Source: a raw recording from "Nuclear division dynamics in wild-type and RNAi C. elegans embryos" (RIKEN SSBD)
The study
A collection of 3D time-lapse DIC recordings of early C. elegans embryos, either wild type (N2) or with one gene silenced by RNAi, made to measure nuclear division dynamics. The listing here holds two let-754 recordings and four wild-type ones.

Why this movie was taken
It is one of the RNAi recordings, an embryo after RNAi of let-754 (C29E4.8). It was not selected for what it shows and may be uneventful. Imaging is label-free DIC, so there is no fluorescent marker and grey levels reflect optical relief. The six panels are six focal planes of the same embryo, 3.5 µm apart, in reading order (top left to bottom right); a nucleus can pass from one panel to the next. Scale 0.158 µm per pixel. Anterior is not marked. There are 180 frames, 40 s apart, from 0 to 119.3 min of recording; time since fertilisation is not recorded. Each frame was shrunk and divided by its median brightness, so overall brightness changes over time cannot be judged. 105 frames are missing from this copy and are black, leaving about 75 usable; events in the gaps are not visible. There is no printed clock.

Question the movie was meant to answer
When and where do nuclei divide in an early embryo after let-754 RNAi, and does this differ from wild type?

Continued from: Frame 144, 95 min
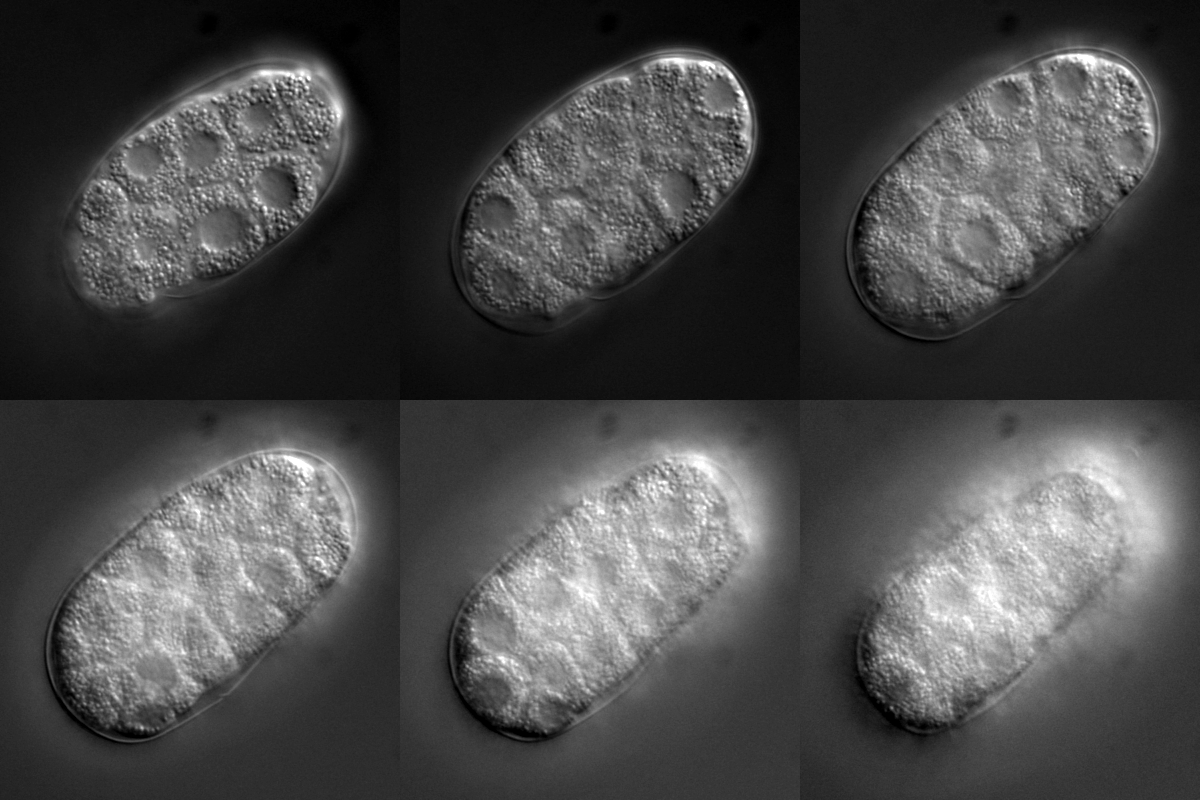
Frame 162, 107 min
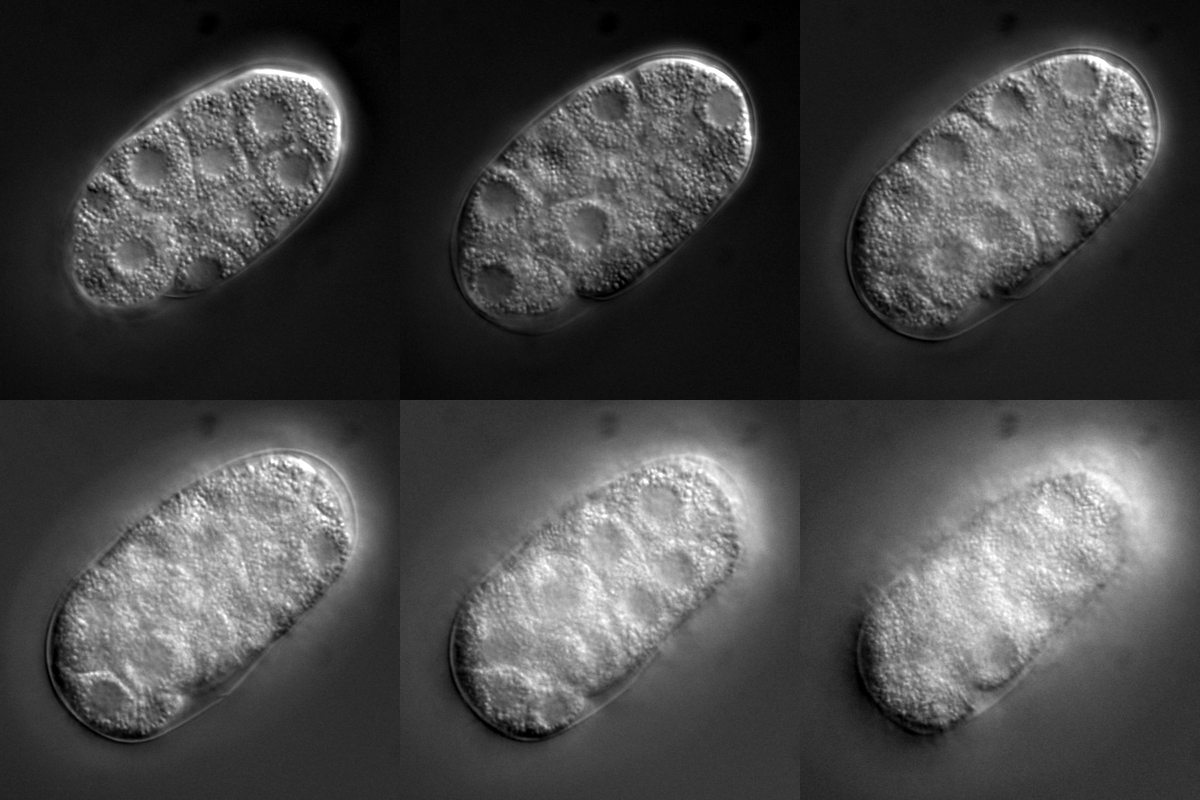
The presumed MS daughters have divided while neither presumed E daughter has, so the embryo probably has about 26 cells, assuming the earlier AB count. The two large MS nuclei soften at 97 min and are gone by 101 min. Smaller nuclei then appear along the ventral surface, one in a small cell beside a deepening cleft, though I cannot match all four granddaughters. The shallow E daughter keeps its single large nucleus, and the deeper one also keeps a single nucleus. In wild type, a P2 signal raises WEE-1.1 in E and lengthens the Ea and Ep cycles to about 40–42 min, against 22–24 min for MSa and MSp, and Ea and Ep ingress at the 26-cell stage [PMC4152275]. Here the shallow E nucleus shifts one plane shallower and slightly inward, so ingression may be starting, but no internalised cell is resolved.

The AB nuclei swell and sharpen in interphase. At the posterior tip, P3's two unequal daughters stay as adjoining small cells, their outlines becoming distinct in deeper planes by 105 min. One of the two presumed C daughters loses its sharp nucleus between 106 and 107 min, probably entering mitosis. Lineage-specific timing persists, giving no sign of let-754 arrest.

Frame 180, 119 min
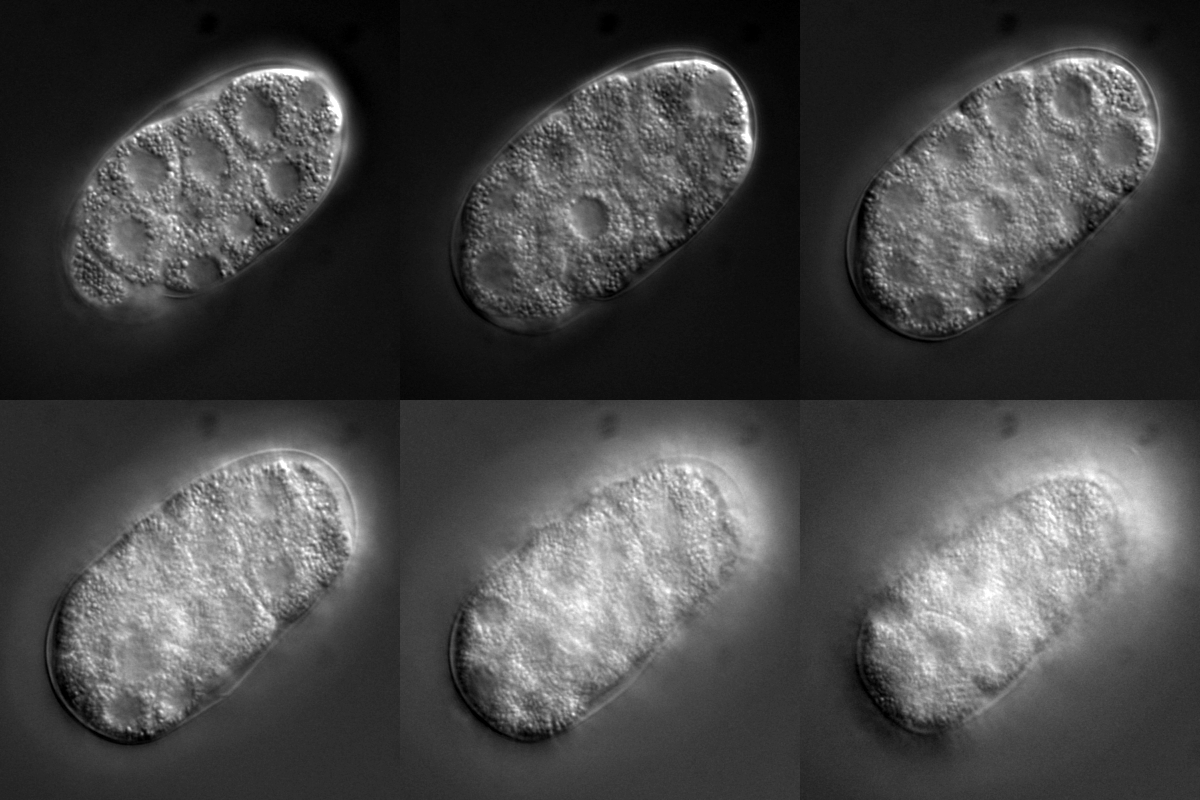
The AB cells are still in a lengthened interphase, perhaps nearing mitosis, while both presumed E daughters remain undivided. AB nuclei are round and sharply bounded at 111 min. By 117–119 min several have grown, from about 3.6 to 4.6 µm across the clear centre in two I could follow, yet they stay smooth, so their envelopes are probably intact. The cells also draw back from the anterior eggshell, as at 89 min. A deeper cleft now separates two cells on the ventral side, but no new AB daughters are resolved, so rounding up may explain both changes.

The shallow E nucleus stays round and has scarcely moved since 107 min, so my suggestion that ingression was starting gains no support. At the posterior tip, the rounded outlines of the presumed D and P4 fade by 117 min. D's single nucleus extends one plane shallower without being lost, which favours flattening over division. The sharp nuclei of both presumed C daughters are gone by 111 min, so they have probably entered mitosis, but I could not resolve their daughters.

About 30 min has passed since the last AB entry into mitosis without another, continuing the gradual lengthening. This embryo shows no let-754 arrest as the recording ends.

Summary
The early embryo divides without growing, and inherited polarity gives its cells different sizes, spindle orientations and cycle lengths. This one began as a zygote. Its deep pseudocleavage furrow relaxed and the pronuclei met by 4 min. By 10 min the spindle was in anaphase, displaced toward the posterior, and cytokinesis was nearly complete at 12 min, giving a larger AB and a smaller P1. AB divided before P1, and the four cells formed the usual diamond by 33 min. The AB pair divided around 46 min, EMS by 51 min and P2 by 57 min, making eight cells. Further AB rounds followed at about 66–70 and 91–95 min. MS and E divided by 79 min, C at about 80 min, P3 unequally at about 88–91 min, and the presumed MS daughters by about 101–107 min. The presumed C daughters lost their nuclei at about 107–111 min. Both presumed E daughters were still undivided at 119 min, and the AB nuclei had swollen but not broken down. Nuclei repeatedly lost their outlines, then re-formed and swelled. Cells rounded up around mitosis and flattened against their neighbours afterwards.

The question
The movie answers this partly. It shows when and where most nuclei divided through about eight cells: the zygote (10–12 min), AB then P1 (27–33), the AB pair (46–47), EMS (47–54) and P2 (54–57). Later AB (64–72, 89–95), MS/E (74–79), C (79–81), P3 (85–91) and MS-daughter (97–107) divisions are less complete because deep planes blur and black frames hide events, and identities rest on position and timing. Order and unequal cleavage match wild type. Pace does not: from the zygote's furrow to the AB pair's takes 35–36 min here against about 27–30 min in four wild-type recordings of this set, and the next AB interval is about 20 min against 14–16. The first two cleavages are 17–19 min apart here. In the other let-754 recording they are about 15 min apart, like wild type. So this embryo runs roughly a quarter to a third slower, but one slow embryo, with temperature and knockdown unknown, cannot be ascribed to let-754.

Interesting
1. The whole schedule is stretched without loss of order, in AB and also in P2, whose furrow follows the zygote's by about 45 min against about 37 min in the one wild type timed for it. Limited ATP could slow every cell alike, as could a cooler stage. The slowing is clear; its cause is unknown. Filming RNAi and wild-type embryos side by side at one temperature, with an ATP sensor, would separate these.

2. The zygote had a small, sharply bounded clearing, about 4 µm across, beside the larger lobe's 7.5 µm nucleus at 0 min. It could be a micronucleus from faulty meiosis or a granule-poor centrosomal region. The later bipolar spindle and single daughter nuclei argue weakly against a persistent extra nucleus. Histone, lamin and tubulin markers would separate these possibilities.

3. Both presumed E daughters kept one round nucleus from about 79 to 119 min, while the presumed MS daughters divided after about 25 min. In wild type these cycles last about 40–42 and 22–24 min [PMC4152275], so the difference fits the normal E-cycle lengthening, but ingression was not resolved. My confidence in their identity is moderate. An END-3 or ELT-2 reporter with a membrane marker could confirm their fate and position, and show whether let-754 RNAi adds delay.

